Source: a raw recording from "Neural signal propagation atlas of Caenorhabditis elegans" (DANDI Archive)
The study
The authors activate single head neurons of immobilized but awake C. elegans one at a time with a cell-sized two-photon spot, usually about every 30 s, while imaging calcium across the head, to measure how activity passes between neurons and compare this with the anatomical wiring.

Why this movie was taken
It is one excerpt of many recordings collected for that map, not chosen for what it shows, and may be uneventful. The animal is a young adult, wild-type background (AML462), with nuclear GCaMP6s (brighter = more calcium) and the light-activated actuator GUR-3/PRDX-2 throughout its neurons. Left: fluorescence; small spots are neuronal nuclei, much larger blobs are probably not neurons. Right: dF/F against the first 7 s, orange up, blue down, saturating at ±85%, each frame averaged with the one before; movement gives paired orange and blue edges. One pulse is recorded, aimed at AVJR, 7.4 to 7.9 s; a ring marks the aim from 3 s before and is red during the pulse, when a flash can be laser artefact. Spinning-disk confocal, 2 volumes/s, 0 to 58.99 s. Each frame is a maximum projection of about 25 planes, so depth is lost; no motion or bleaching correction. Scale not recorded; the picture may be rotated or mirrored.

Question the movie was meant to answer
Does calcium change in the targeted neuron or in any other neurons after the pulse, and if so where, when and in which direction?

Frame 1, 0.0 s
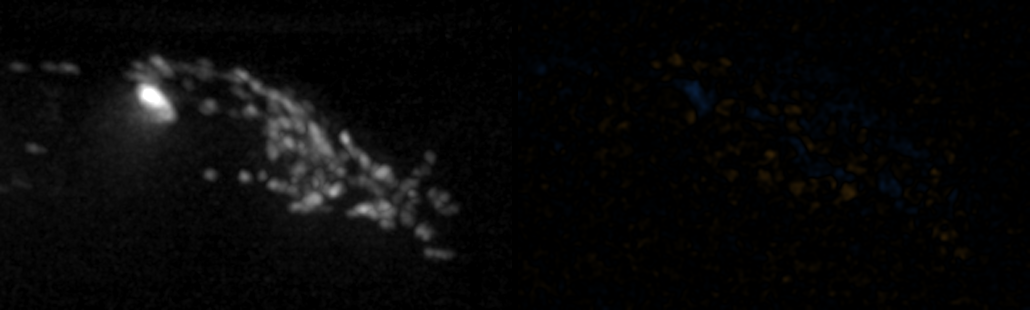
The system is the head nervous system of an immobilized, awake worm, where most neurons sit in ganglia around the nerve ring and exchange signals through chemical synapses, gap junctions and released peptides. Dozens of neuronal nuclei crowd the head and thin out toward its probable tip. A sparse file trails back toward the body, perhaps along the ventral cord. The large, intensely bright body behind the ganglia is probably not a neuron; it may be a coelomocyte.

Depolarization opens voltage-gated calcium channels, and nuclear GCaMP6s reports the calcium that reaches the nucleus, a delayed and smoothed readout of activity. GUR-3 with PRDX-2 makes the neurons light-sensitive, so the spot should depolarize AVJR, an interneuron of the lateral ganglia with processes in the nerve ring and ventral cord. Known wiring links AVJ to command interneurons such as AVD, so one question is whether its activation recruits them or others, or instead lowers calcium elsewhere.

For now the network is near its baseline. Only weak, scattered positive and negative differences appear among the nuclei, consistent with modest spontaneous activity, noise or slight tissue shifts. No neuron shows a large transient, and the pulse is over 7 s away, so nothing here is evoked.

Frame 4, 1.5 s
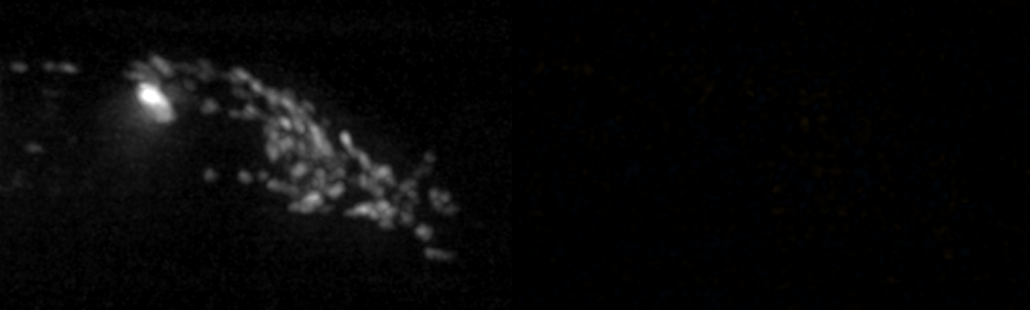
The head neurons stay at rest, with no calcium transient in any nucleus between 0 and 1.5 s. The weak differences seen at the start fade within about a second, leaving only faint speckle across the ganglia and the trailing file.

The way they faded helps choose among the earlier explanations. They weakened together across many nuclei and in the large, probably non-neuronal body, which fits a slight tissue shift or settling, plus extra noise in a first frame with no earlier one to average with, better than spontaneous firing. Calcium bound to GCaMP6s in a nucleus usually takes seconds to decay, so real transients should have outlasted this and stayed confined to particular cells.

Resting calcium is probably held steady by pumps balancing small leaks. Because these seconds belong to the baseline itself, near-zero values show stability, not silence: neurons with steady calcium, high or low, look the same here.

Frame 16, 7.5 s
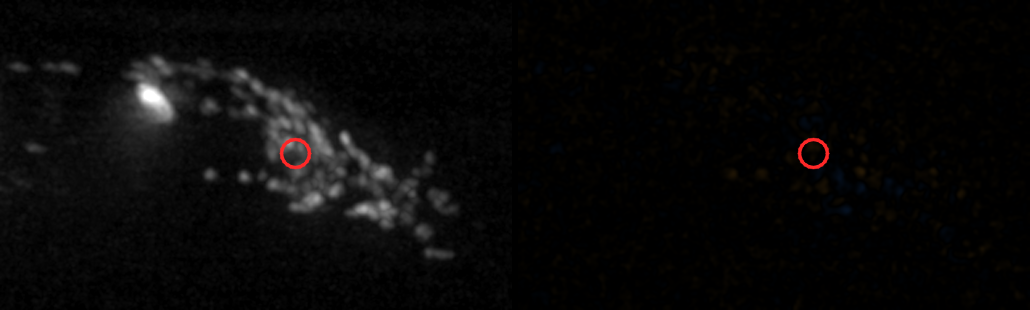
The light pulse has just begun, and AVJR shows no identifiable calcium rise yet. The ring encloses a mostly dim patch with nuclei at its margin, and this single volume is about a fifth brighter across its interior, though not outside it. A brightening that fills the ring within about 0.1 s of pulse onset is more likely laser artefact than calcium in one nucleus. In this strain, light probably acts through GUR-3 and PRDX-2 by way of peroxide sensing to depolarize the cell; calcium must then enter, reach the nucleus and bind GCaMP6s, so a real response should come later.

The rest of the head network stayed quiet through the baseline. Faint increases and decreases now lie side by side among the ganglion nuclei around and ahead of AVJR, but weak decreases were already there at 6.5 s. Two isolated nuclei behind the main cluster are slightly up now and were slightly down at 2.5 s. This mixed, reversing pattern fits small tissue shifts better than signals spreading from AVJR, although weak spontaneous activity remains possible.

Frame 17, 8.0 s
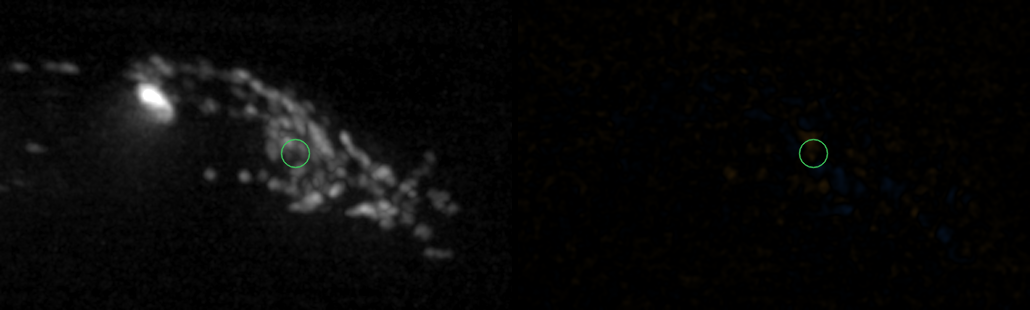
AVJR has not visibly responded half a second after pulse onset. A faint signal inside the aim ring and just past its edge is mostly left over from the pulse, because this change image is averaged with the previous volume, which overlapped the laser. In this volume alone the ring's interior is already back within about 6% of baseline. Calcium bound to GCaMP6s in a nucleus could not clear that quickly, so laser light explains the flash better than a response.

This silence is not evidence of failure. Light must first act through GUR-3 and PRDX-2, probably by way of peroxide, and calcium must then build up in the nucleus, so a real response would be expected to start later and grow over seconds.

No other neuron has clearly joined in. The weak decreases ahead of AVJR and the slight increases behind it largely keep the places they had as the pulse began, so they are probably tissue shift, not inhibition or excitation passed on from AVJR.

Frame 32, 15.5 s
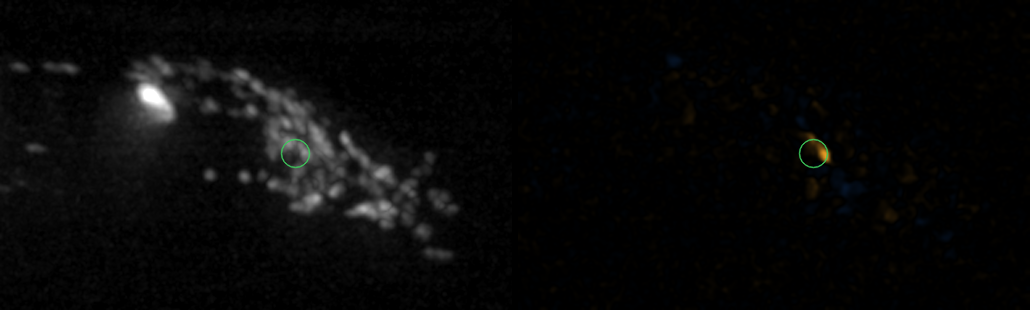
AVJR, or a neuron touching its position, is now in a strong, sustained calcium rise. The GCaMP6s signal is confined to one nucleus-sized spot at the forward edge of the aim ring. It stays flat until about 9 s, is first clear at 10.5 s, reaches roughly twice its resting brightness by about 13.5 s and is still nearly that high at 15.5 s.

The laser was off throughout, and no matching decrease borders the spot, so neither leftover light nor movement explains it well. The lag of roughly 3 s after pulse onset probably reflects slow GUR-3/PRDX-2 signalling plus calcium entering the nucleus; a delayed response in a neighbour, or chance spontaneous activity, remains possible. Persistence suggests continuing calcium entry, slow clearance or both.

While this cell is still near its peak, weaker rises appear from about 14.5 to 15 s along the ring's rear margin, about 35% up by 15.5 s, and at a nucleus beside the ring, about 25% up. Both may be neighbours starting to respond. Elsewhere, the weak decreases ahead of AVJR predate the pulse, and a faint increase further forward is too small to call recruitment.

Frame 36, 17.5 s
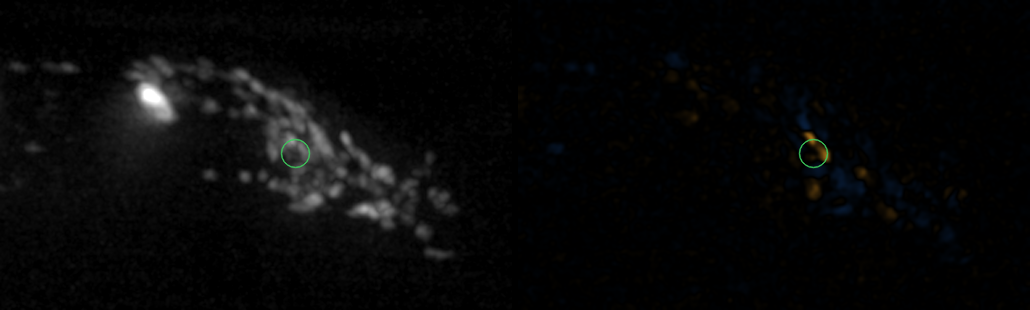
The first neuron, probably AVJR, is starting to recover: its GCaMP6s signal stays high through 16.0 s, then eases to about half of its peak by 17.5 s. Calcium entry has probably fallen below the rate of pumping and buffering, although GCaMP6s and the nucleus both slow the visible decay.

Meanwhile the weaker rise along the ring's rear margin strengthens into a separate spot by 16.5 s and persists, so it is probably a second nucleus. A third nucleus, beside the ring, was faintly up at 15.5 s and gains to about 45% by 17.5 s. Because both rises began while the first cell was still near its peak, delayed excitation from AVJR, directly or through other cells, could produce this order, but so could independent activity or stray light acting on neighbours.

By 17.5 s decreases border the second spot and appear across the ganglia and trailing file. Much of this scatter is probably movement, perhaps in depth, since the head as a whole has hardly shifted sideways. That makes the small new increases further forward doubtful, but it explains the two growing rises less well.

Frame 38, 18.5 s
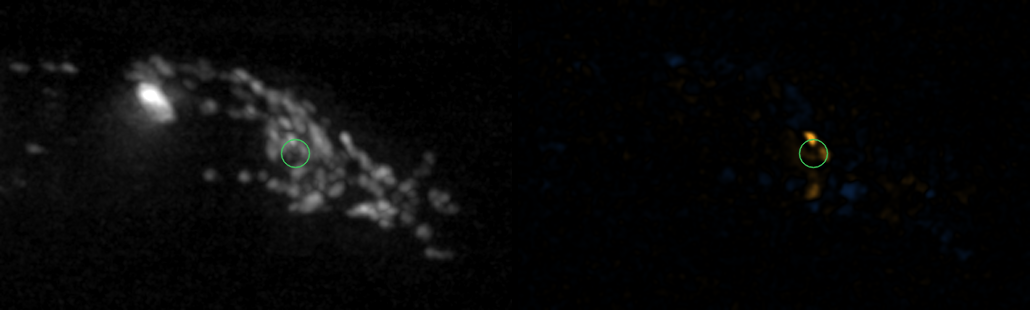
The second neuron, on the rear margin of the aim ring, is now the most active cell: its GCaMP6s signal climbs through 18.0 s and by 18.5 s exceeds that of the first, probable AVJR, which keeps declining. Both nuclei were raised together at 17.5 s, so this is not one nucleus sliding across the ring. Calcium is probably still entering the second cell while the first clears its load.

Movement is a poor explanation for this cell, because the decrease bordering it fades as its rise grows. The third nucleus, beside the ring, stays up, making a sustained response more plausible there, although a small decrease still borders it.

The sequence fits slow excitation from AVJR through synapses, gap junctions or peptides, but the second cell's rise began only about 7 s after pulse onset, and that delay cannot exclude spontaneous activity. Farther forward, the small increases mostly fade or change place, so they were probably tissue shift. One patch of decrease ahead of AVJR persists, but decreases there predate the pulse and do not establish inhibition.

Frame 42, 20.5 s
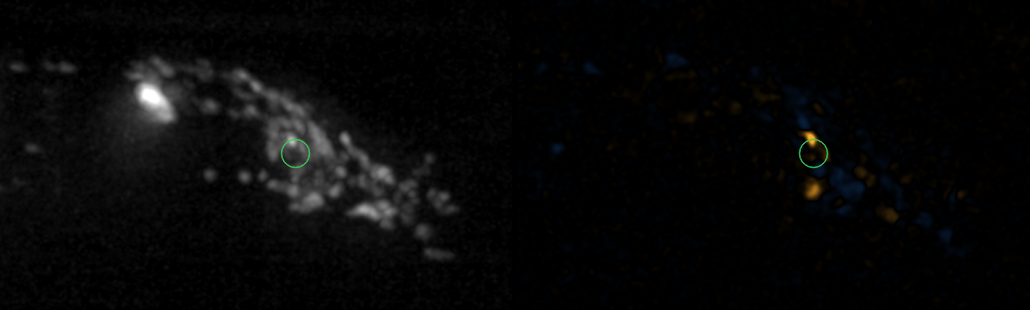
The activity is passing to different cells. The first neuron, probably AVJR, has almost returned to baseline by 20.5 s, so pumps and buffers have cleared most of its calcium about 13 s after the pulse. The second neuron, on the ring's rear margin, is still climbing, so entry still exceeds removal; its brightest part is past the display limit, which hides the growth.

The third neuron, beside the ring, climbs through 19.5 s and then holds while its bordering decrease fades, making a real calcium rise more convincing than tissue shift. Its growth as AVJR clears could reflect slow relay through the second neuron or peptides, or a slow response to AVJR itself; independent activity remains possible.

Farther forward, another nucleus-sized patch is weakly raised from 19.0 s onward, a possible but unproven recruit. The decrease ahead of AVJR persists and broadens at 20.5 s, but new paired increases and decreases appear with it, including beside the second neuron, so movement probably contributes and inhibition is not established.

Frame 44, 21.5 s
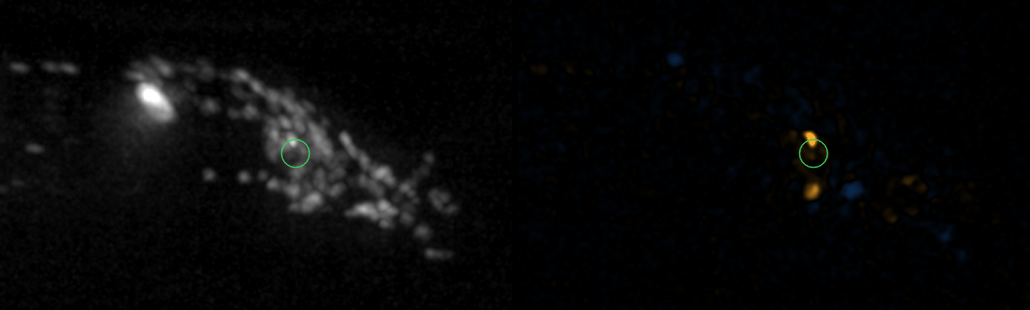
The second neuron, on the rear margin of the aim ring, keeps gaining calcium through 21.5 s, so entry still exceeds pumping. The third, beside the ring, stays strongly raised. The first, probable AVJR, remains near baseline, so both now outlast it. Continued input, slow peptide signalling or each cell's own sustained depolarization could maintain them; this brief interval cannot separate these.

The broad scatter of decreases largely fades, as expected of tissue settling, but one compact, nucleus-sized decrease ahead of the third neuron remains, about a third below its starting level. This nucleus was among the brightest in the ganglia at rest, so a real fall in one tonically active cell's calcium is plausible, perhaps from reduced calcium entry. Bleaching alone fits poorly, because other bright nuclei nearby lose much less. Its decline began too gradually to be tied to the pulse, so inhibition by AVJR is not shown.

The possible recruit farther forward weakens while another faint increase appears beside it, making its recruitment less convincing.

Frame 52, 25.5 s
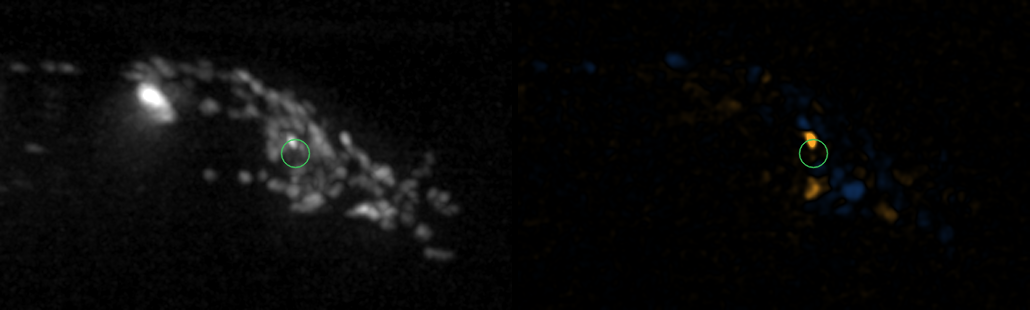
The second neuron, on the ring's rear margin, gains calcium through 25.5 s while the third declines, so the two cells now follow separate courses. The second roughly doubles its resting brightness, past the display limit, which hides the growth; a continuing rise this long after the pulse suggests persistent depolarization or continued input. The third peaks near 22.0 s and weakens to about half of that by 24.5 s, probably because pumping has overtaken entry, then regains a little. Its patchy, less compact signal by 25.5 s also suggests some tissue shift.

The compact decrease ahead of the third neuron deepens gradually to over 40% and keeps its place. Surrounding tissue does not brighten to match, and other bright nuclei keep most of their signal, so falling calcium in one cell explains it better than displacement or bleaching. Reduced tonic input or inhibition relayed from active neighbours could cause this. Two weaker falls also grow without reversing, one behind the second neuron and one in the file near the large bright body, so they are less likely to be movement than the scattered flicker across the ganglia.

The weak increase farther forward stays in place from 22.0 s, making that recruit somewhat more plausible than I judged at 21.5 s.

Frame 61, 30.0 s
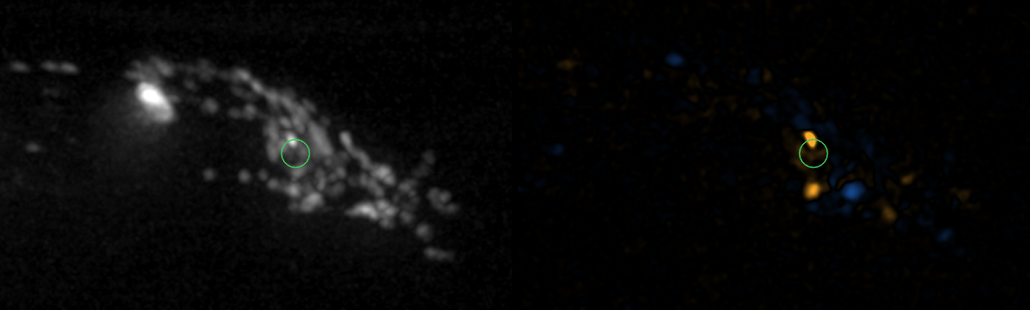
The third neuron, beside the ring, regains calcium rather than continuing to recover: after a shallow low between 24 and 26.5 s, its GCaMP6s signal strengthens to a compact, clear rise by 30.0 s. Entry has probably overtaken pumping again, through renewed input or its own fluctuating depolarization. Its outline alternates between spread and compact, so tissue shift probably exaggerated the decline I described at 25.5 s. A rebound more than 20 s after the pulse is weak evidence for a direct effect of AVJR.

The second neuron reaches a plateau from about 26 s at roughly twice its resting brightness, which suggests sustained depolarization rather than one slowly clearing load. The compact decrease ahead of the third neuron deepens to about 60% while fainter decreases around it come and go. So large a loss in one of the brightest nuclei, without matching loss in its neighbours, supports a real fall in one cell's calcium over bleaching.

The first neuron's site, at the forward edge of the ring, begins to regain signal from about 27 s and is raised by about a third at 30.0 s. A new calcium rise in probable AVJR could explain this, though the interval is too short to be sure. In the trailing file one nucleus also brightens gradually, and the forward increase persists weakly.

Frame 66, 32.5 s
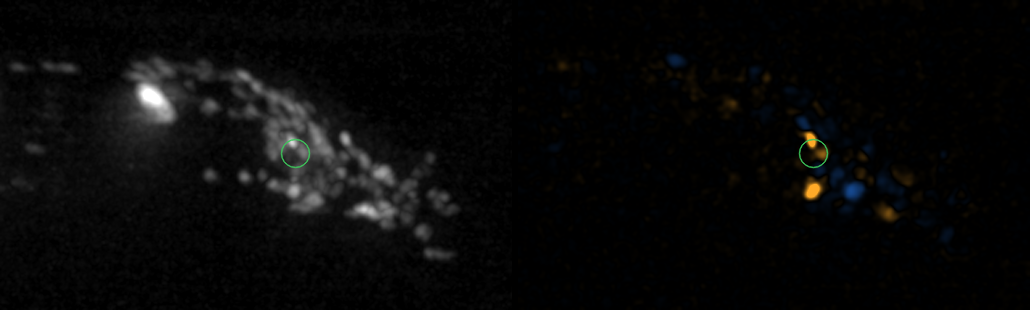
The third neuron, beside the ring, is in a renewed calcium rise that now exceeds the second: its GCaMP6s signal climbs steadily from 30.0 s to a peak near 32.5 s, almost three times its resting brightness, although the display saturates from 31.5 s. The continuous, compact growth makes real calcium entry more convincing than tissue shift, probably from renewed input or a fresh depolarization of its own.

The first neuron, probably AVJR, is rising again. Its site climbs from about a third above baseline at 30.0 s to about 75% at 32.5 s, compact again at the forward edge of the ring. The signal lies slightly nearer the ring's centre than the first response did, so a closely overlapping neighbour could contribute. With no new pulse, feedback from active partners or spontaneous activity could explain it.

The second neuron holds its plateau. A decrease on its far side from the ring's centre, only slight before 27 s, is now about 20% and growing, perhaps another cell losing calcium. The compact decrease ahead of the third neuron persists near 65%, and the trailing-file nucleus and the forward site stay raised. Sustained, partly independent activity now fits better than one wave passing outward from AVJR.

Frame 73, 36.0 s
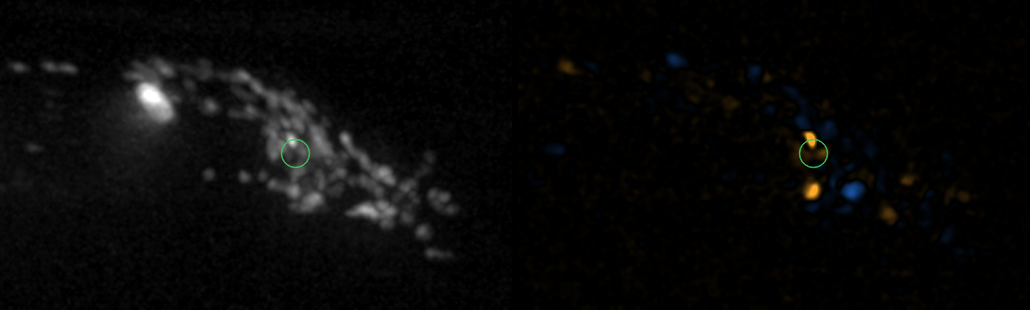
The third neuron, beside the ring, is starting to recover. Its GCaMP6s signal falls from its peak near 32.5 s through 36.0 s, though the nucleus remains strongly raised. Pumping probably now slightly exceeds calcium entry, without the spreading outline that confused its earlier dip. The second neuron begins to ease too, from about 34 s, but only slightly, and much of the change is hidden above the display limit.

At the first neuron's site, the renewed rise holds at roughly 60 to 85% above baseline and is strongest near 35.0 s, before a drop at 36.0 s. This is close to the level of its first response, which makes renewed calcium entry in probable AVJR, or in a cell overlapping it, more plausible. Volume-to-volume dips shared with faint patches farther forward are probably small tissue movements laid over it.

The compact decrease ahead of the third neuron deepens slightly to about 70% through these fluctuations, which favours a lasting fall in one cell's calcium. The weaker decrease on the far side of the second neuron also grows slowly to about 30%. The forward increase and the trailing-file nucleus stay raised.

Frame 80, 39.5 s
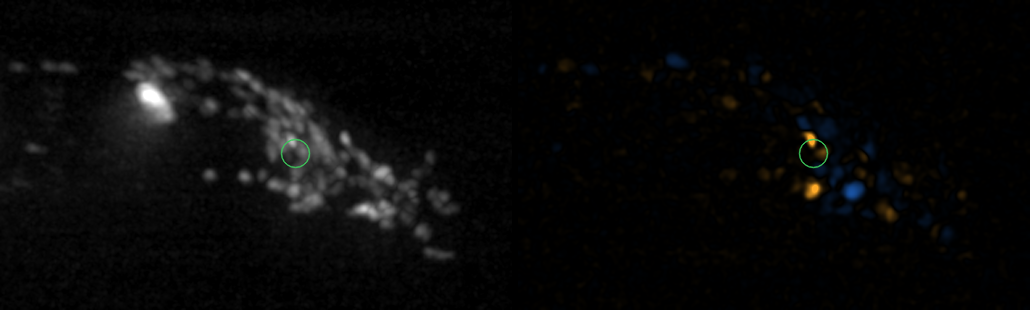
The third neuron, beside the ring, fluctuates rather than recovering as I suggested at 36.0 s. Its GCaMP6s signal keeps weakening to a low near 37.0 s, still well above baseline, then recovers through 39.5 s to roughly its level at 36 s. Calcium removal probably outpaced entry briefly before entry regained the lead. This second dip and rebound, after the one near 25 s, suggests fluctuating depolarization or input. The nucleus again looked stretched at the low and compact at the rebound, however, so movement or a change in focus probably exaggerates the swing.

The second neuron does not follow that dip but declines steadily, by about a quarter over this interval, so its depolarization is probably easing. The first neuron's site falls back from its peak but stays raised by about 35 to 60%, so its renewed activity is weaker, not gone.

The compact decrease ahead of the third neuron barely changes while the third dips and rebounds, so the third cell's moment-to-moment activity is unlikely to be setting it. The forward increase and the raised nucleus in the trailing file persist.

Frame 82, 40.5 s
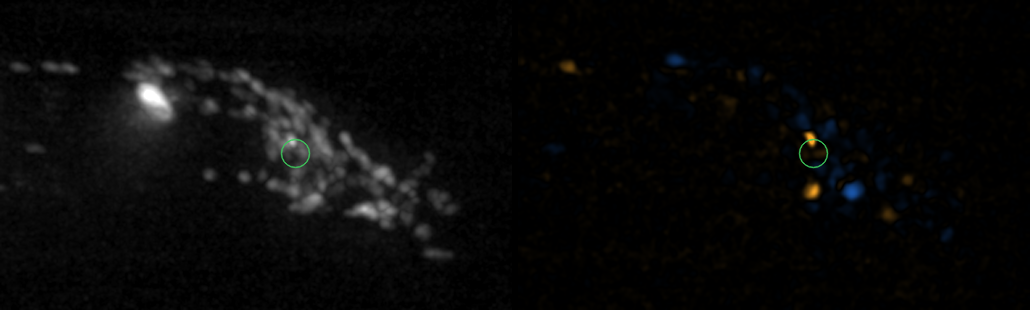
The active cells change little over this second. The third neuron's rebound levels off: its GCaMP6s signal peaks around 40.0 s and eases slightly by 40.5 s, so calcium entry and removal are probably close to balance. A faint decrease appearing along its edge means a small shift could account for the easing. The second neuron stays strongly raised; its slow decline is too gradual to resolve over one second.

The signal at AVJR's site dips to about 30%, no more than its usual volume-to-volume flicker, so it does not show that the renewed activity has ended. The compact decrease ahead of the third neuron and the forward increase both persist.

In the trailing file, one nucleus reaches about 80% above baseline while the decreases beside it fade. It has brightened gradually for more than 10 s, which looks like a slow calcium rise in a cord neuron rather than paired movement edges. It began about 15 s or more after the pulse, so it cannot be tied to AVJR.

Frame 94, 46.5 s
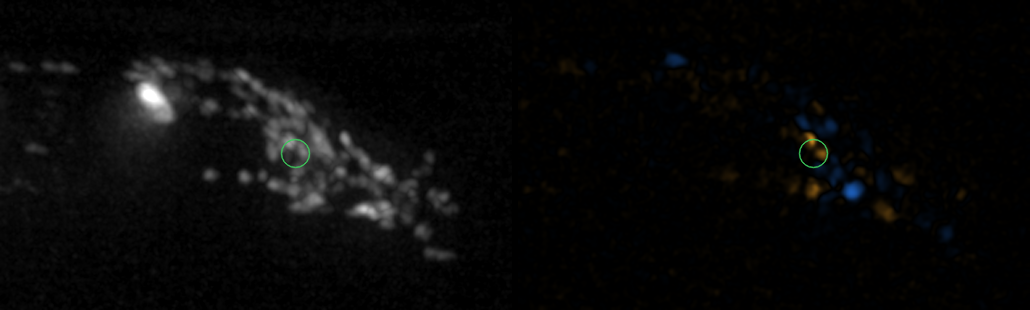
The second and third neurons are both losing calcium. The third's GCaMP6s signal falls from 41.5 s to a weaker, spread-out rise by 44.5 s and stays there, near 60%. The second continues the slow decline it began in the mid-thirties and is about half of its plateau by 46.5 s. Depolarization has probably weakened in both, letting pumping outpace entry. The third looks stretched again, so movement probably adds to its decline.

At the forward edge of the ring, where probable AVJR first responded, calcium strengthens from 43.5 s and holds at about 50 to 70% through 46.5 s. It has now been raised for more than 15 s, which makes lasting reactivation plausible, perhaps spontaneous or through feedback, though a cell overlapping AVJR could contribute.

The compact decrease persists unchanged as both neurons fade, so it does not track their activity. On the far side of the second neuron, the other decrease has deepened gradually to over 40%, a second candidate for a real calcium fall. The forward increase remains. The trailing-file nucleus declines from its earlier high but stays raised, so it fits a slow transient in a cord neuron better than flicker.

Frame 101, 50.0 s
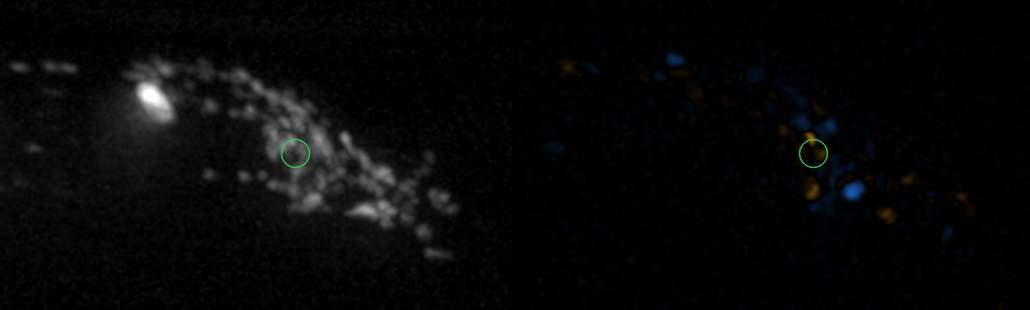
Two of the active cells are drifting back toward baseline. The second neuron, on the ring's rear margin, loses calcium slowly, and by 50.0 s its GCaMP6s signal is about a third above rest, down from about half at 46.5 s. This slow decline fits depolarization easing off while pumps clear calcium.

The third neuron recovers slightly, becoming more compact around 47.5 to 48.5 s, then eases by 50.0 s as faint decreases gather beneath it. This swing is much weaker than its earlier rebounds and could be partly movement.

The signal at the probable AVJR site eases but does not clear: it holds at about 40 to 55% above baseline with small volume-to-volume flicker, so the renewed rise outlasts the decline of its neighbours.

The compact decrease ahead of the third neuron stays strong, nearly 80% below its starting level, while the second and third weaken, so it probably does not depend on their ongoing activity. Other bright nuclei keep most of their signal, so a lasting calcium fall explains it better than bleaching. The decrease on the far side of the second neuron holds near 45%. The forward increase wavers but persists weakly.

